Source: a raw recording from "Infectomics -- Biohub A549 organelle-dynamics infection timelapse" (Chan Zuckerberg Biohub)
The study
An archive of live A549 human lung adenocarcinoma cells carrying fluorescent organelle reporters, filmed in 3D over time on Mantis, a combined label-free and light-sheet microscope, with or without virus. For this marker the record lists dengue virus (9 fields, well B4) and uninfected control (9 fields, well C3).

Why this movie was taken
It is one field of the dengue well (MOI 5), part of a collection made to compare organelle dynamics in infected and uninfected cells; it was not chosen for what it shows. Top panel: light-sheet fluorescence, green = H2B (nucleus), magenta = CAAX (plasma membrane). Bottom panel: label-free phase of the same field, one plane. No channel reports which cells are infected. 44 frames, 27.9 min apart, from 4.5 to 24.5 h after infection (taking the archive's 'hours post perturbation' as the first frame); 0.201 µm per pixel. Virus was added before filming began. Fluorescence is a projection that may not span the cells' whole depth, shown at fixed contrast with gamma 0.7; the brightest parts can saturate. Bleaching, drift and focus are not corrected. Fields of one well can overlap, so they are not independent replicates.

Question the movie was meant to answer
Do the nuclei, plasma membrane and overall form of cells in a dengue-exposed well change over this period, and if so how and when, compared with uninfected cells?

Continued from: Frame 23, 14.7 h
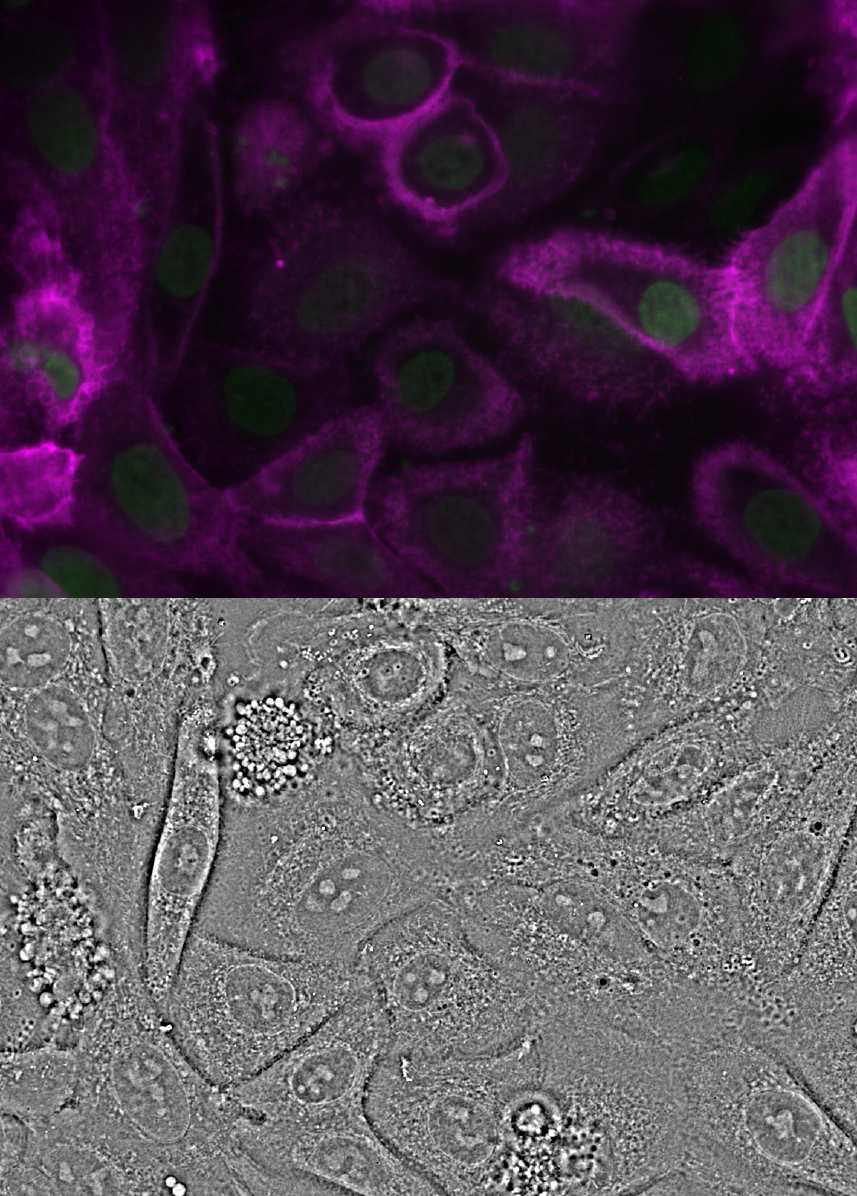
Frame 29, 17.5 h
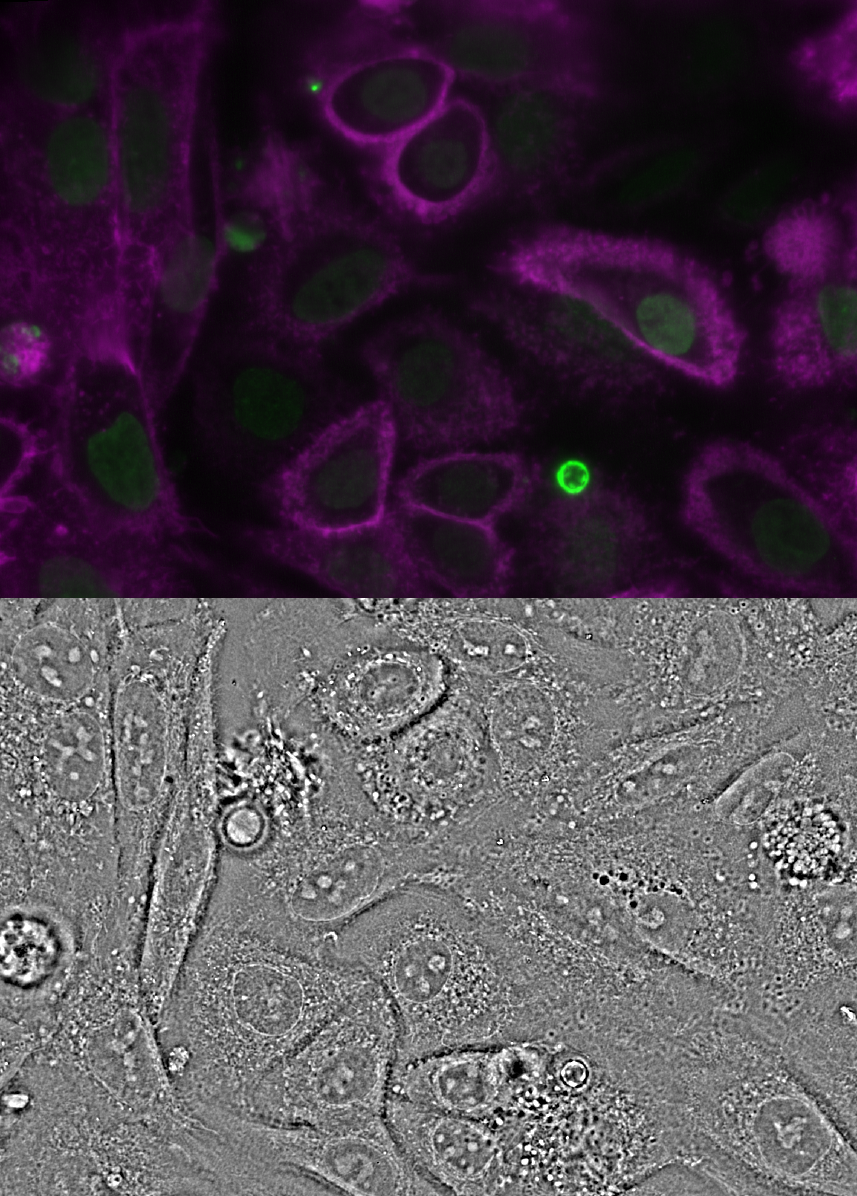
Death and division continue side by side. The CAAX-rich neighbour of the strongly labelled cell keeps a smooth oval nucleus until 16.6 h. By 17.1 h it has contracted into a ball of blebs without a recognisable nucleus, probably by apoptosis like the earlier ones. The surviving neighbour's edge becomes smooth and rounded where their contact was lost. At the field's border, blebs appear by 16.6 h where another CAAX-rich cell had been, probably one more death.

Older corpses are changing too. Smooth spheres appear beside two of them, perhaps ballooning blebs as their membranes fail (secondary necrosis). One holds diffuse H2B at 16.1 h and by 16.6 h is a far brighter sphere about 8 µm across, which then shrinks to a bright rim. Its total signal rises more than tenfold, which compaction of the same chromatin cannot produce, so it more likely moved into the sampled depth; the rim still suggests chromatin against its boundary.

Meanwhile, a cell next to the lower corpse rounds by 15.2 h with aligned chromosomes and retraction fibres. It becomes two daughters by 15.7 h, which flatten and regain nucleoli. Death is therefore selective, but neither marker shows whether infection decides which cells die.

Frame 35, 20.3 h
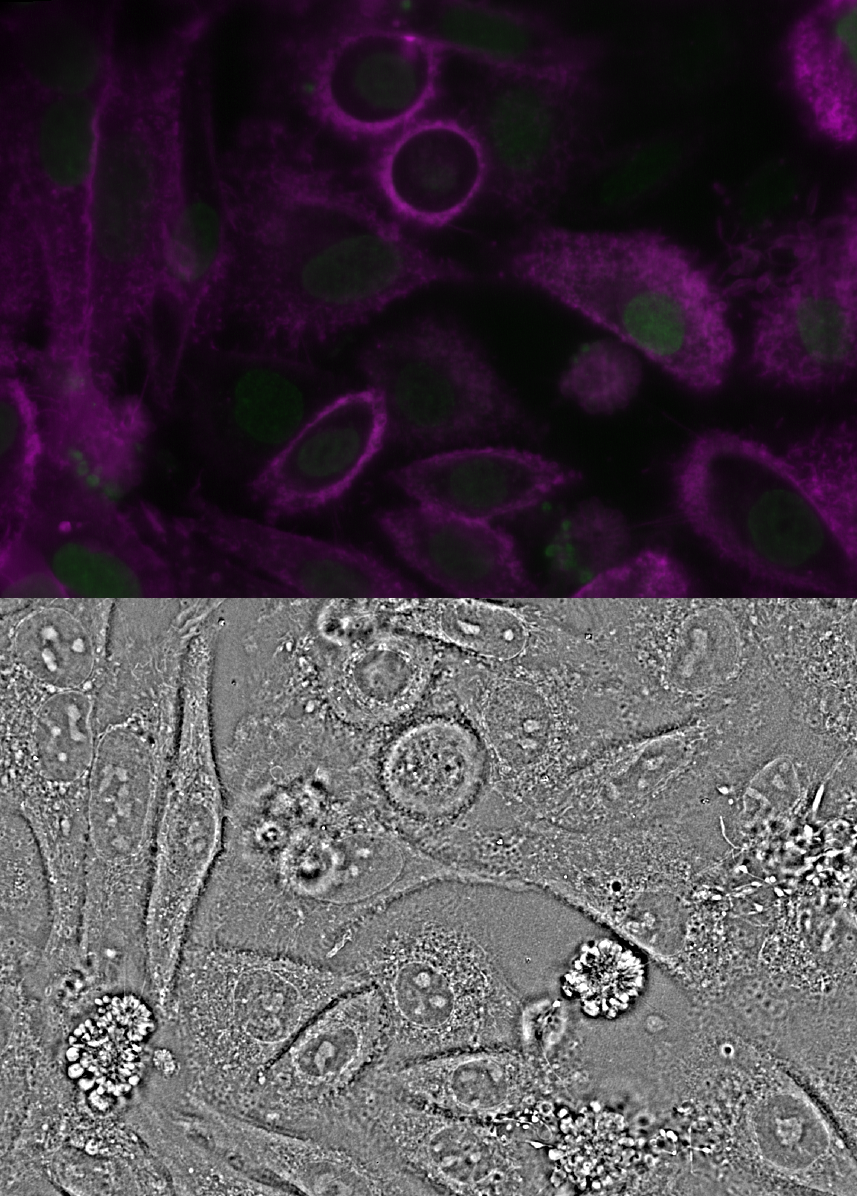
Death is now outpacing visible renewal, and the sheet is losing continuity. The broad cell beside the strongly labelled one is still spread at 18.0 h but a ball of blebs by 18.5 h. Its collapse leaves a smooth-edged opening that persists to 20.3 h, so neighbours have not resealed this one. The cell whose lamella had closed the first gap follows: its nucleus is indented but intact at 18.9 h, distorted by 19.4 h and a few H2B clumps from 19.8 h, again suggesting apoptosis. Beside the lower corpse, a dim nucleus that had stayed diffuse to 19.4 h breaks into H2B clumps at 19.8 h as a fresh ball of blebs appears, so another cell has probably died there. The H2B-rimmed sphere fades away, probably as its chromatin degrades or disperses.

Survivors are also losing contact. A polygonal cell narrows to a spindle, leaving retraction fibres at 18.9 h, and the two CAAX-outlined neighbours round up gradually and separate, the lower outline drawing in from about 22 to 18 µm across. Without visible chromosome condensation, its rounding could be mitotic entry, de-adhesion or pre-death stress. I see no completed division. Uninfected fields show no comparable wave of death, while other dengue-exposed fields do, which favours dengue over cumulative light damage.

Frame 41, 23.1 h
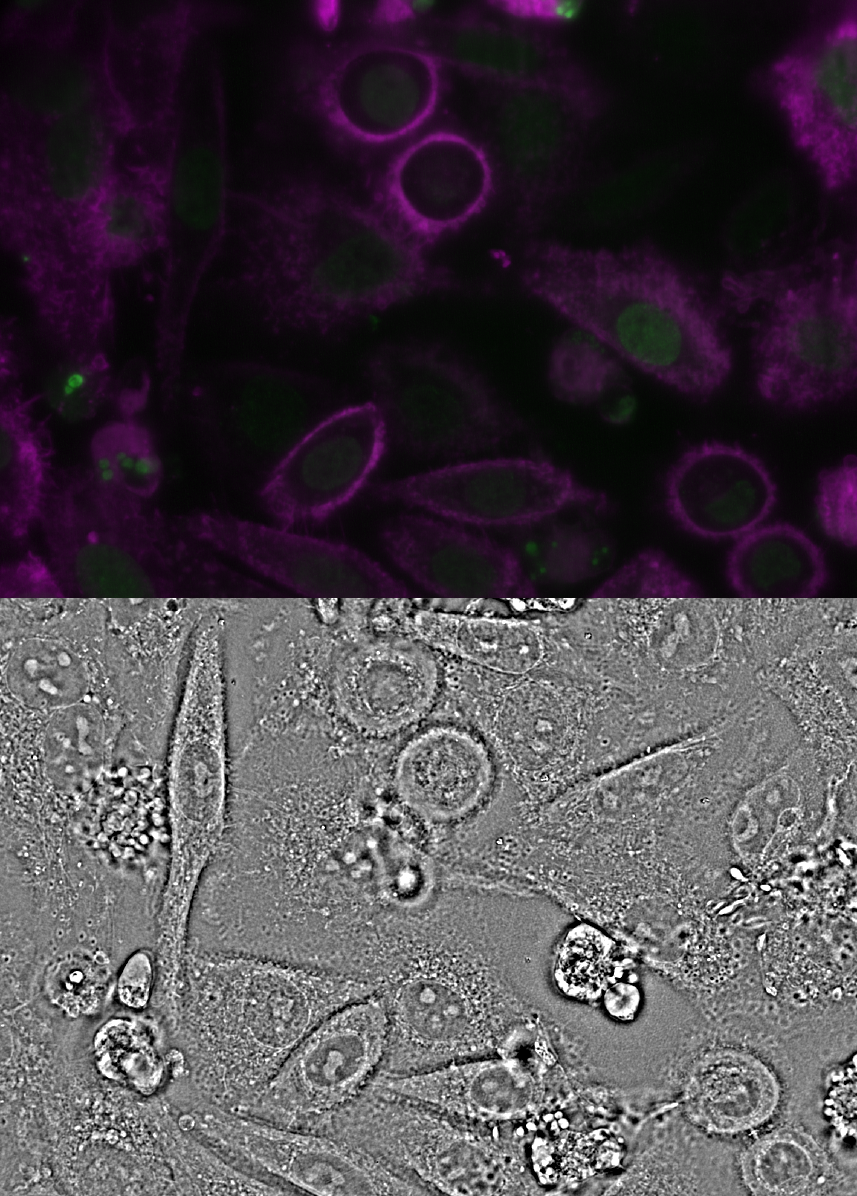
Division and death still run in parallel. The large cell beside the lower corpse, spread with an interphase nucleus until 20.8 h, rounds with irregular condensed chromosomes by 21.2 h, separates them into two masses by 21.7 h and becomes two daughters by 22.2 h. Chromatin has since decondensed, but the daughters are still round at 23.1 h, so re-spreading lags behind nuclear re-formation.

A narrow cell beside the spindle-shaped one, intact at 22.6 h, is a ball of blebs by 23.1 h, and a cell at the field's edge has probably died too. Two older corpses change from clustered blebs to smooth, swollen blisters, one containing H2B. This fits secondary necrosis, in which failing membranes let water in.

The two CAAX-outlined neighbours have now stayed round for about three hours without chromosome condensation. This argues against mitotic entry, which I had left open, and favours lost adhesion or stress. Some cells in an uninfected field also round up with intact nuclei over these hours, so this behaviour alone does not point to virus. The opening remains unsealed.

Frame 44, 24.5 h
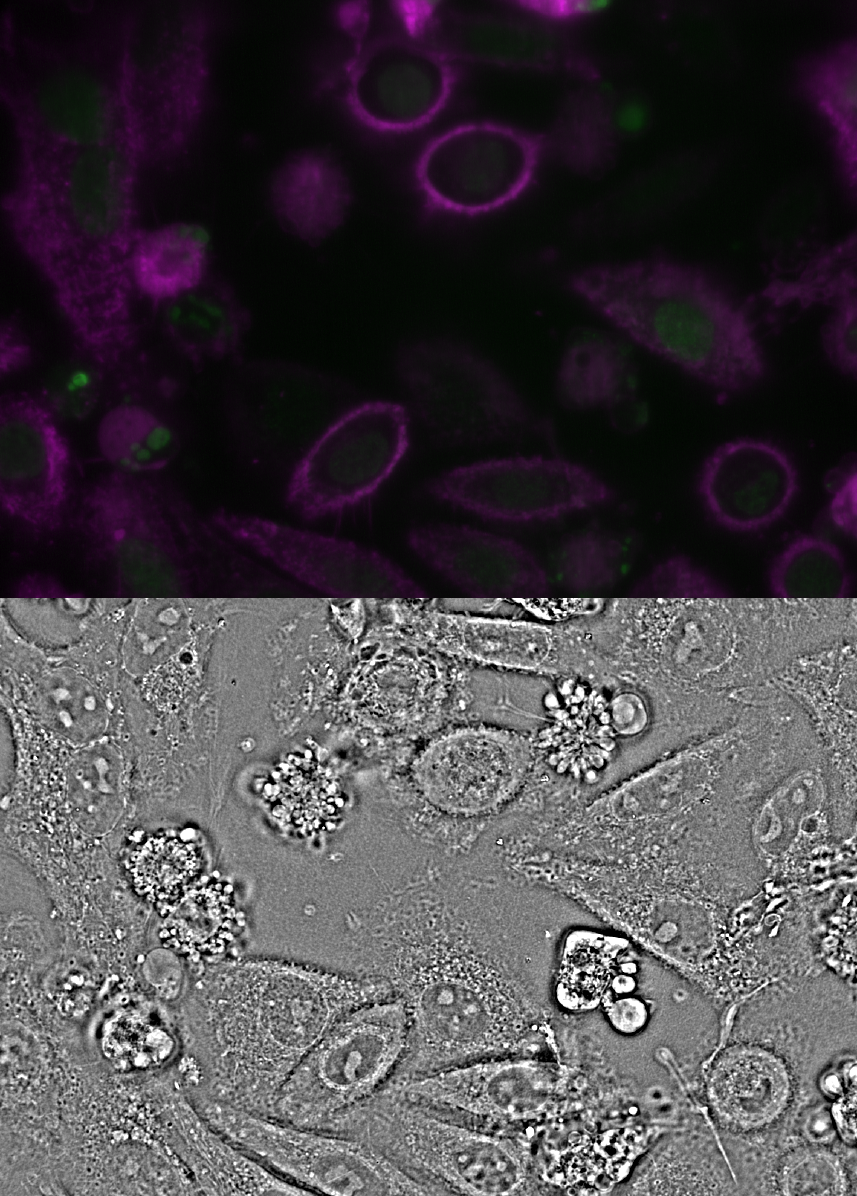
Death accelerates at the end: three cells that were still spread at 23.1 h collapse, probably by apoptosis. By 23.6 h the broad cell below the two rounded neighbours and the flat cell beside them are balls of blebs, and faint parallel retraction fibres mark the broad cell's former footprint. The spindle-shaped cell follows by 24.0 h. Its H2B first keeps the elongated nuclear shape and then gathers into strands, as condensing chromatin would. These losses enlarge the opening. A cell at its lower edge extends a granular lamella into the space, but does not close it.

One new corpse grows a smooth, H2B-containing blister, and H2B clumps in an older one merge into fewer, larger bodies. The lower rounded neighbour becomes oval, about 22 by 16 µm, with a thin skirt, probably partial re-spreading, so its rounding was not a commitment to death. The recent daughters stay round but separate.

Over 20 hours, a dividing, gap-closing sheet became discontinuous through asynchronous death from about 12 h. Three uninfected fields stayed free of this while other dengue-exposed fields shared it, so exposure to the dengue inoculum is the likeliest cause. The timing is early: another A549 study at the same dose, with every cell infected, saw no obvious change in morphology at 28 h [PMC3966871].

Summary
A549 cells form a sheet in which neighbours adhere, crawl and divide, so its continuity depends on spreading and division outweighing loss. H2B reports chromatin and CAAX the cell surface; neither reports infection. From 4.5 to about 11 h the sheet maintained itself: cells retracted and re-spread, lamellae closed a gap, and two cells divided (6.8-7.8 h and 9.2-9.6 h).

From 12.4 h individual cells collapsed into blebs, each within about one frame, with H2B clumping or fading, probably by apoptosis. At least eleven died in view by 24.5 h, three of them between 23.1 and 24.0 h, and about three more at the field's edges. Some corpses later grew smooth blisters, probably secondary necrosis. Three more cells divided after death began (around 12.9, 15.2 and 21.2 h), so decline was selective. An opening left by a death at 18.5 h was never resealed, and surviving neighbours rounded or narrowed. H2B dimmed in nuclei that stayed intact, much as in uninfected wells, so this is mainly bleaching and not chromatin loss.

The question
Yes for cell form and survival, with limits on cause. Up to 11.9 h the changes are ordinary migration and mitosis, also seen in uninfected fields. After that, affected cells bleb and lose their nuclei, corpses accumulate (17.5 h), and by 24.5 h the sheet has openings and several rounded survivors. Many surviving nuclei remain oval with nucleoli, so I see no uniform nuclear change before death.

Two other dengue-exposed fields also accumulate blebbing corpses, whereas three uninfected fields keep dividing and show no such collapse. By 24.5 h strongly refractile, corpse-like material covers about 2-6% of the three dengue fields and at most 0.1% of the three controls. Because the controls were filmed and dimmed alike, light damage alone is an unlikely cause. Dengue exposure is the likeliest, but fields within a well are not independent, only one well of each kind was compared, and no marker shows which cells were infected. Death from 12 h is also early: A549 cells all infected at the same dose showed no obvious change in morphology at 28 h in another study [PMC3966871], while a live reporter in U2OS cells detected dengue protease from about 8 h [PMC9640912]. Virus strain, inoculum contents or imaging stress combined with infection could explain the speed.

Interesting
1. Re-spreading after mitosis may slow. Early daughters flattened within about an hour, and so did late daughters in two uninfected fields (formed around 19 h), whereas those formed by 22.2 h here were still round at 24.5 h despite re-formed nuclei. Adhesion may be failing while the cell cycle still works. Confidence is low to moderate, because there is only one such pair here. Time re-spreading in both wells and stain paxillin and active integrin.

2. Two neighbours rounded gradually, the lower one from about 17 to 20 h, without chromosome condensation, and it partly re-spread by 24.5 h. Rounding here was reversible and separable from death. Cells in an uninfected field also rounded with intact nuclei at similar times, so this may be crowding or imaging stress and not a viral effect. Count such cells in both wells, then stain the same fields for dengue NS3 or double-stranded RNA.

3. Cells died one by one while others divided. Unequal infection, different infection timing or secreted signals could explain this; I am sure of the asynchrony only. Combine a live dengue reporter with a caspase-3 sensor, and compare caspase inhibition, interferon-receptor blockade, heat-inactivated inoculum and reduced light dose.

